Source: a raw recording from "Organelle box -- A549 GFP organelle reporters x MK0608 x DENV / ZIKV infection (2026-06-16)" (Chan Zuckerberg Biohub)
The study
Live A549 human lung adenocarcinoma cells carry one GFP organelle marker and one mCherry virus reporter. Wells combine MK-0608, an inhibitor of viral genome replication, or its solvent DMSO with no infection or infection by the virus matching the reporter.

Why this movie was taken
It is one of 16 fields of dengue-infected cells with 30 uM MK-0608; the same marker was filmed in infected DMSO wells and uninfected wells with DMSO or drug. Top left: GFP-SEC61B (endoplasmic reticulum). Top right: label-free phase, one plane. Bottom left: mCherry pAL40, a dengue infection sensor; from general knowledge, not the record, such sensors are anchored in the endoplasmic reticulum and move to the nucleus when the viral protease cuts them. Bottom right: merge, GFP green, mCherry magenta. Four frames, at 0, 6, 12 and 18 h after the first; filming began a few hours after virus was added; dose not given. 0.353 µm per pixel. GFP is a maximum projection that may miss some depth; gamma 0.7, bright parts can saturate; bleaching, drift and focus uncorrected. Cells can move, divide or detach unseen between frames. Fields of a well may overlap and are not independent replicates.

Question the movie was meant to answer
In dengue-exposed cells given MK-0608, where is the sensor signal over 18 h, does it differ between cells, and does the endoplasmic reticulum or cell appearance change?

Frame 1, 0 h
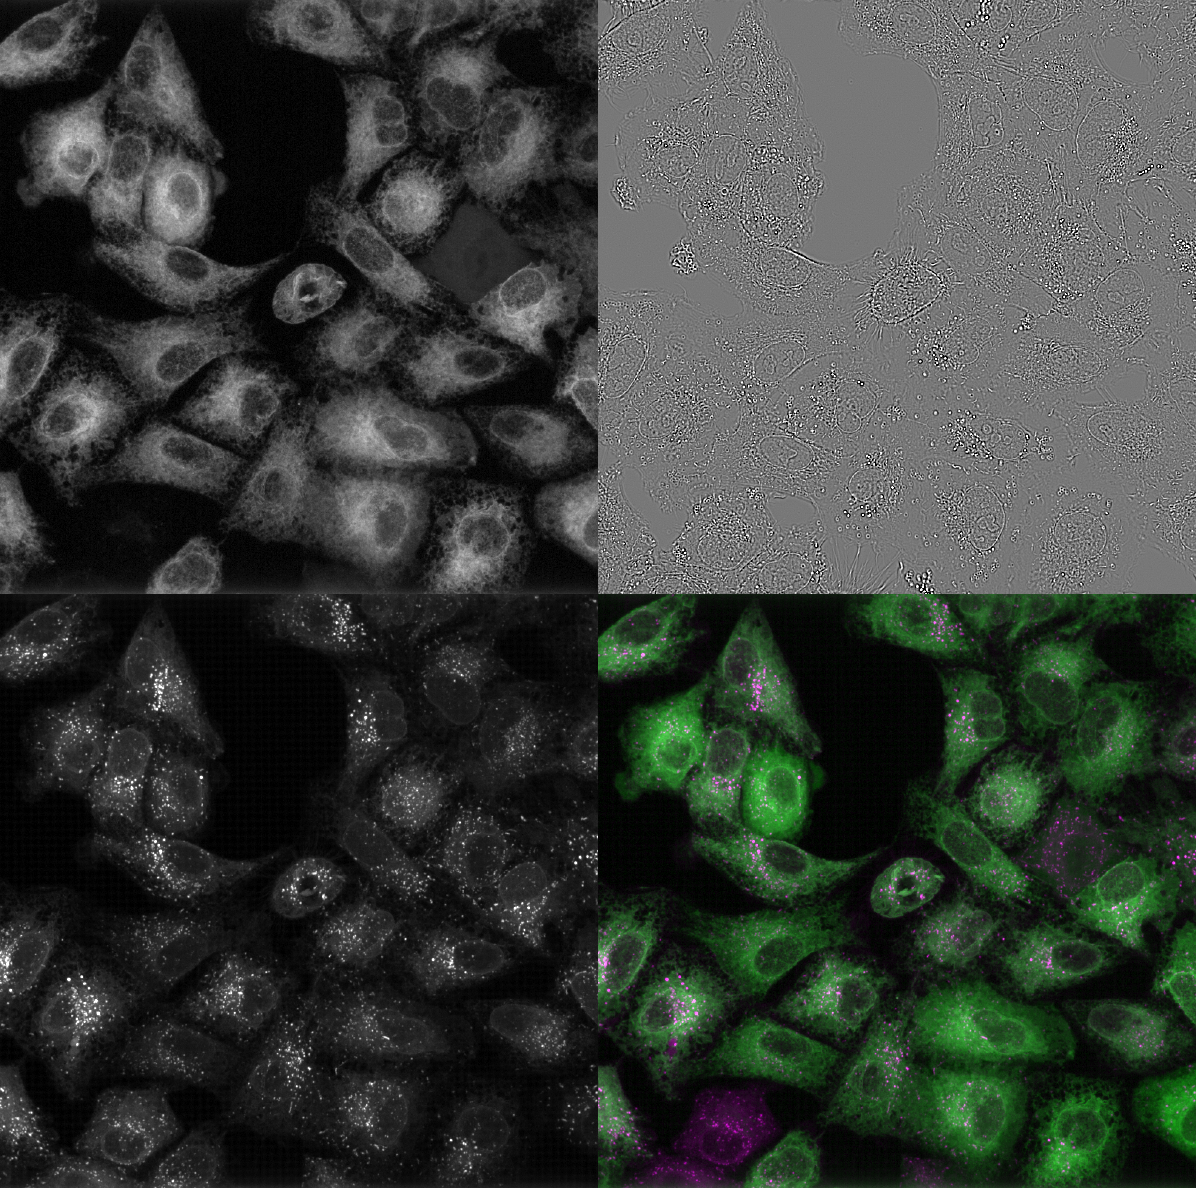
These A549 cells carry an endoplasmic reticulum (ER) marker and a dengue reporter. GFP-SEC61B, a subunit of the protein translocon, labels ER that is continuous with the nuclear envelope. In dengue infection generally, the incoming RNA is translated at the ER, and the NS2B-NS3 protease cuts the polyprotein; it should also cut the sensor's tether, letting mCherry enter the nucleus. MK-0608, a nucleoside analogue, blocks the polymerase rather than the protease, so input genomes could still make a little protease, but amplification should fail. The movie asks whether any cells nonetheless release the sensor.

At this point the sensor looks largely uncut: mCherry forms a faint cytoplasmic haze and nuclear rims, and no interphase nucleus clearly stands out as filled. Its brightest signal is puncta, often clustered beside the nucleus, probably lysosomes holding degradation-resistant mCherry, though aggregates are possible. Cells differ in puncta and expression, and a few have sensor but almost no GFP, so these differences need not reflect infection.

The ER looks ordinary, dense near nuclei and netlike peripherally. One rounded cell with retraction fibres holds both markers around a dark centre, probably mitosis. This early frame cannot separate drug block from infection too recent to detect, or from unexposed cells.

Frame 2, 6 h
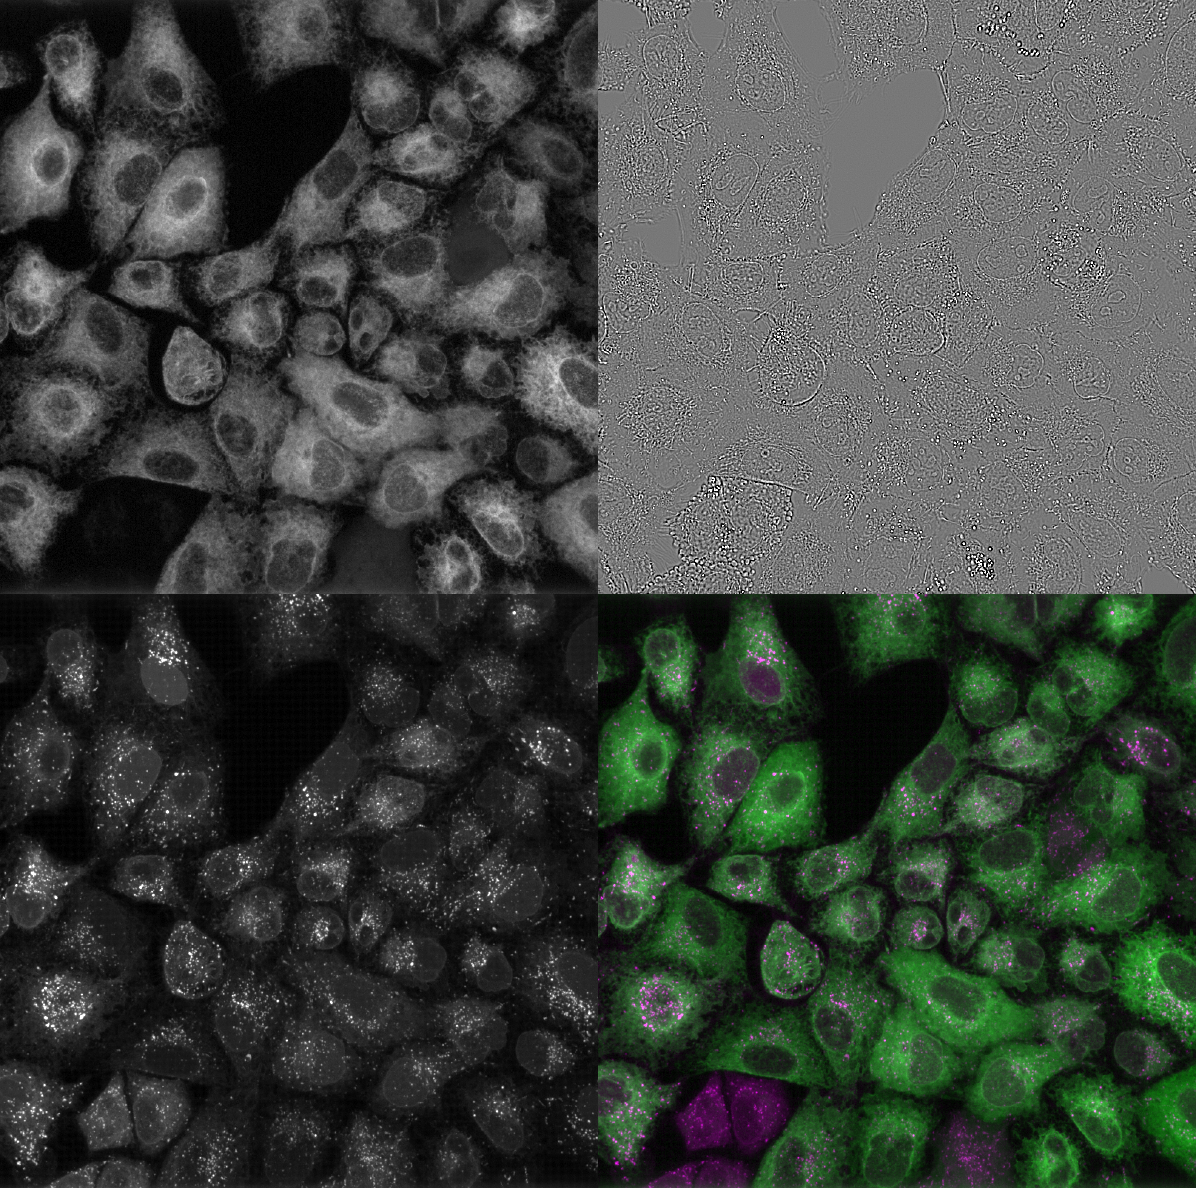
One cell now appears to have released the sensor, and a few others may be starting. mCherry fills the nucleus of the tapered cell at the top of the left-hand group, probably the one whose puncta were clustered beside an unfilled nucleus at 0 h. Its neighbour just below and an elongated cell bordering the gap may show weaker filling, but they are hard to separate from the haze seen in ordinary nuclei; most nuclei remain unfilled. This pattern fits NS2B-NS3 cutting the tether so that mCherry gathers in the nucleus. Protease translated from incoming genomes could do this with the polymerase blocked, but incomplete inhibition is also possible. Virus-independent cleavage is less likely, because uninfected cells with or without the drug show no such filling. Uneven virus entry could explain the cell-to-cell differences.

The puncta persist in both kinds of cell and are equally common in uninfected cells, so they do not report cleavage. The ER stays netlike with clear nuclear rims, even in the filled cell. Small cells, some in apparent pairs, now crowd the centre, and a rounded cell lacks a visible nuclear outline, so division probably continues, though six-hour gaps hide lineages.

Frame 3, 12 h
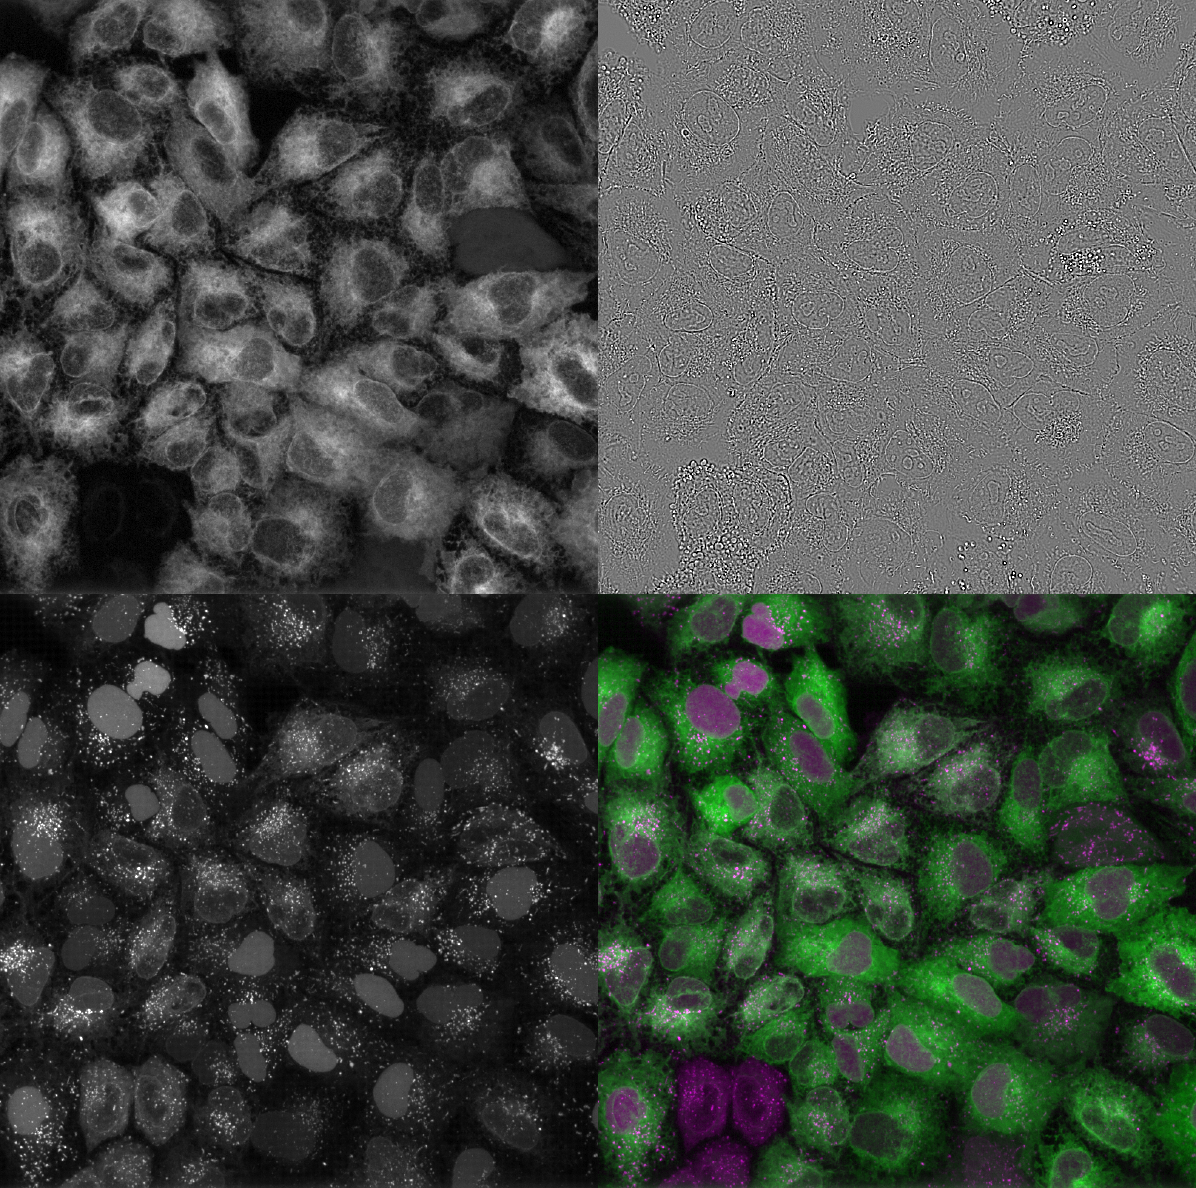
Sensor release has spread from at most a few cells to a large minority, perhaps half of the field, so protease activity probably keeps accumulating despite MK-0608. mCherry now fills many nuclei evenly, most strongly in the upper-left group, while their cytoplasm keeps puncta but little netlike sensor. The cell just below the GFP-poor cell on the right, probably the same one as at 6 h, has gone from a faint to a clearly filled nucleus. Neighbours with dark nuclei retain sensor in the ER and nuclear rim, as do the sensor-rich, GFP-poor pair at lower left, so high expression alone does not cause filling.

Freed mCherry can build up even under constant protease, so brighter nuclei need not mean genome replication. In two infected DMSO fields at this time nearly all nuclei are filled and many cells hold compact ER patches, so release here is probably delayed by the drug rather than prevented; one well each cannot exclude other differences, such as virus dose or cell density. The ER stays netlike here, without obvious collapse or the DMSO-type patches. Some filled nuclei are lobed, but lobed nuclei were already present at 0 h. Cells have largely closed the gap, with no evident widespread rounding.

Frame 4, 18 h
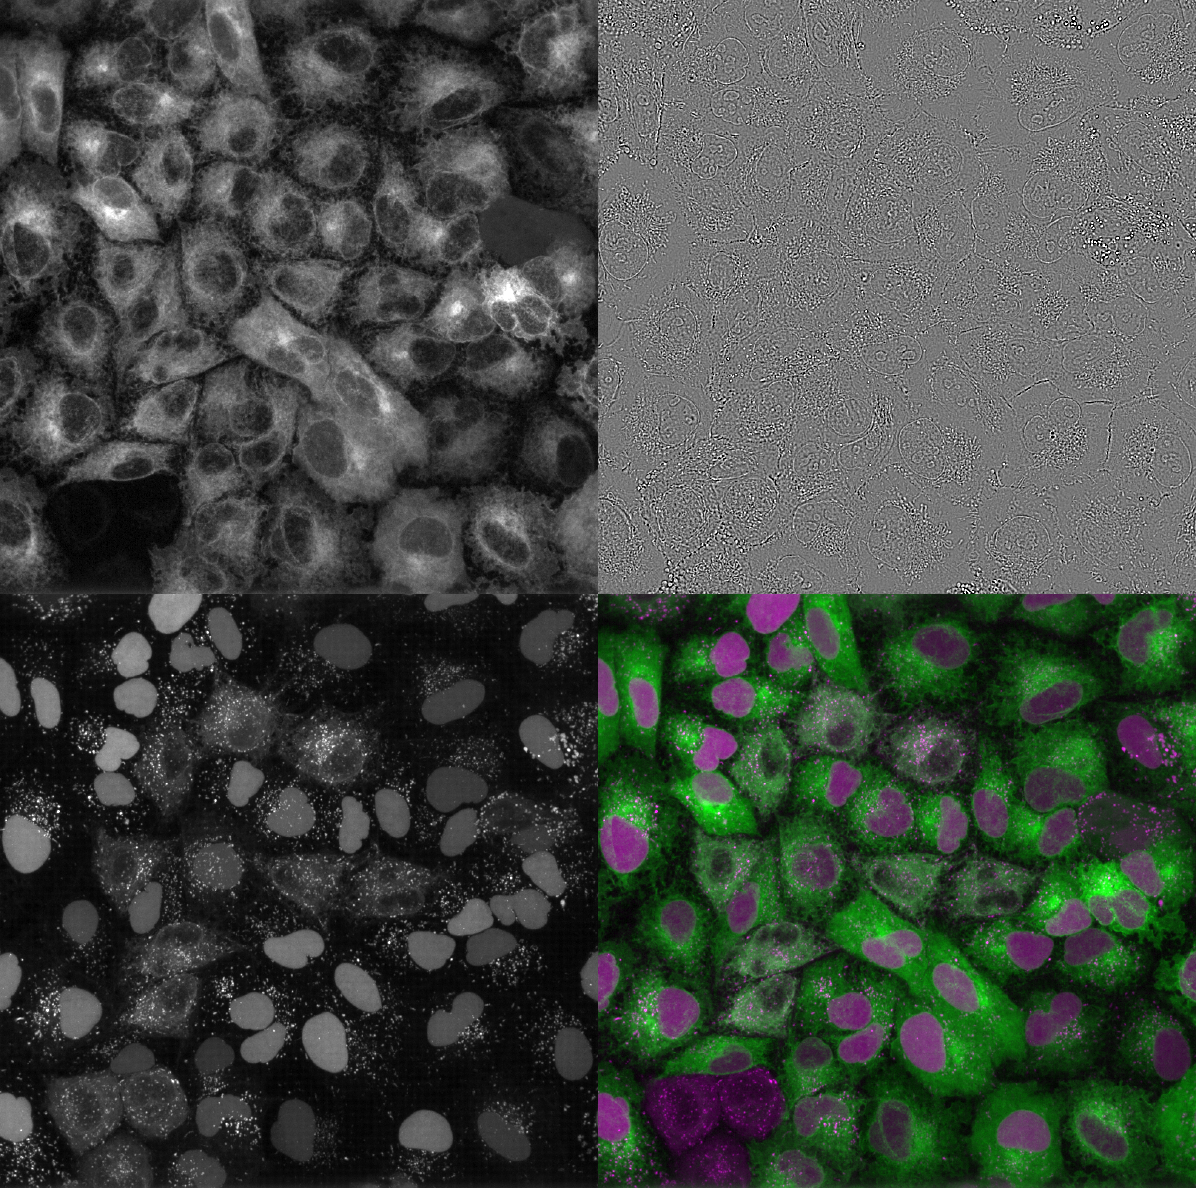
Sensor release has now reached most cells, about four in five, so viral protease is probably active across much of the field despite MK-0608. mCherry evenly fills most nuclei, often more brightly than at 12 h, while their cytoplasm keeps mainly puncta. About ten cells hold out, including several in the centre and the sensor-rich, GFP-poor group at lower left. They retain sensor in the ER around dark nuclei, so they probably escaped infection or lag behind it. The GFP-poor area on the right, which showed two dark nuclei at 12 h, now has one dark and one moderately filled nucleus, so its cells can release the sensor too.

The ER now differs too. In several filled cells GFP-SEC61B concentrates in a compact juxtanuclear patch, often within a nuclear indentation; the holdouts stay netlike without such patches. Live imaging of Zika infection, with similar findings for dengue, shows ER gathering into perinuclear replication compartments [PMC10754076], so this probably reflects viral protein build-up. Uninfected cells with or without the drug rarely form such patches, while infected DMSO cells form more and brighter ones from 12 h. Release and ER gathering therefore look like the ordinary infection programme, later and weaker under MK-0608. This makes partial replication more plausible than leftover protease from incoming genomes, though slow translation of those genomes remains possible. Cells remain attached, with no widespread rounding.

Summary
In these A549 cells, GFP-SEC61B marks the ER, where dengue RNA is translated, and the mCherry sensor should stay tethered there until NS2B-NS3 protease frees it to enter the nucleus. MK-0608 targets the polymerase, so it should limit genome amplification without directly blocking cleavage.

At 0 h the sensor lay in cytoplasmic haze, nuclear rims and puncta, with no clearly filled interphase nucleus. One nucleus had clearly filled by 6 h and perhaps a few faintly, then perhaps half by 12 h and about four in five by 18 h, while filled cells lost netlike sensor from the cytoplasm. Cleavage therefore probably outpaced new sensor synthesis in those cells. About ten holdouts kept sensor around dark nuclei. The ER stayed netlike until 12 h; by 18 h several filled cells had gathered it into compact patches beside the nucleus.

This progression suggests accumulating viral protease, through partial replication or sustained translation of incoming genomes. Cells crowded and closed the gap without widespread rounding, so they remained viable enough to stay attached and probably divide.

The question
The movie answers the descriptive question clearly. The sensor is cytoplasmic at 0 h, clearly enters one nucleus by 6 h and many by 12 h, and fills most at 18 h. Cells differ strongly: brightly filled nuclei sit beside unfilled ones at 12 and 18 h. The ER changes modestly and late, with juxtanuclear patches at 18 h, while phase shows no obvious widespread damage.

Comparison fields show what this means for the drug. A second field of this well follows a similar course. Uninfected cells with or without MK-0608 show no nuclear filling and rarely form ER patches, so both changes come with infection. In two infected DMSO fields many nuclei fill by 6 h and nearly all by 12 h, and bright ER patches are common from 12 h. MK-0608 therefore probably delays and weakens the response without preventing it. Published half-maximal doses of this compound against flaviviruses, dengue included, are about 5–15 µM [PMC4862633], so some replication at 30 µM is plausible. Release still does not measure genome replication, and one well per condition cannot exclude differences in dose or density; viral RNA counts would be needed.

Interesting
1. The ER patches at 18 h often sit in nuclear indentations of filled cells, and infected DMSO cells have larger patches and many deeply lobed nuclei. Viral membrane factories may press on the nucleus, or the ER may simply fill an existing hollow, since lobed nuclei were present at 0 h and also occur in uninfected cells. Confidence is moderate for the association and low for cause. Staining for NS3 and double-stranded RNA, plus finer time-lapse, would test this.

2. Several holdouts at 18 h are adjacent pairs or groups. Sisters may inherit an uninfected or resistant state, or virus may have reached the field unevenly. Confidence is low because lineages were not followed. Tracking every 10–15 minutes, then viral RNA FISH, would separate these.

3. GFP-poor cells do not behave alike. The sensor-rich group at lower left has almost no GFP and stays mostly uncut, whereas the area on the right holds diffuse rather than ER-shaped GFP and has one filled and one dark nucleus at 18 h. In infected DMSO fields many GFP-poor cells release the sensor, so weak GFP alone does not mean resistance. The lower-left group may be related cells that escaped infection, or abundant sensor may mask weak cleavage. Confidence is low. Measuring viral RNA and NS3 in cells matched for sensor level would test it.

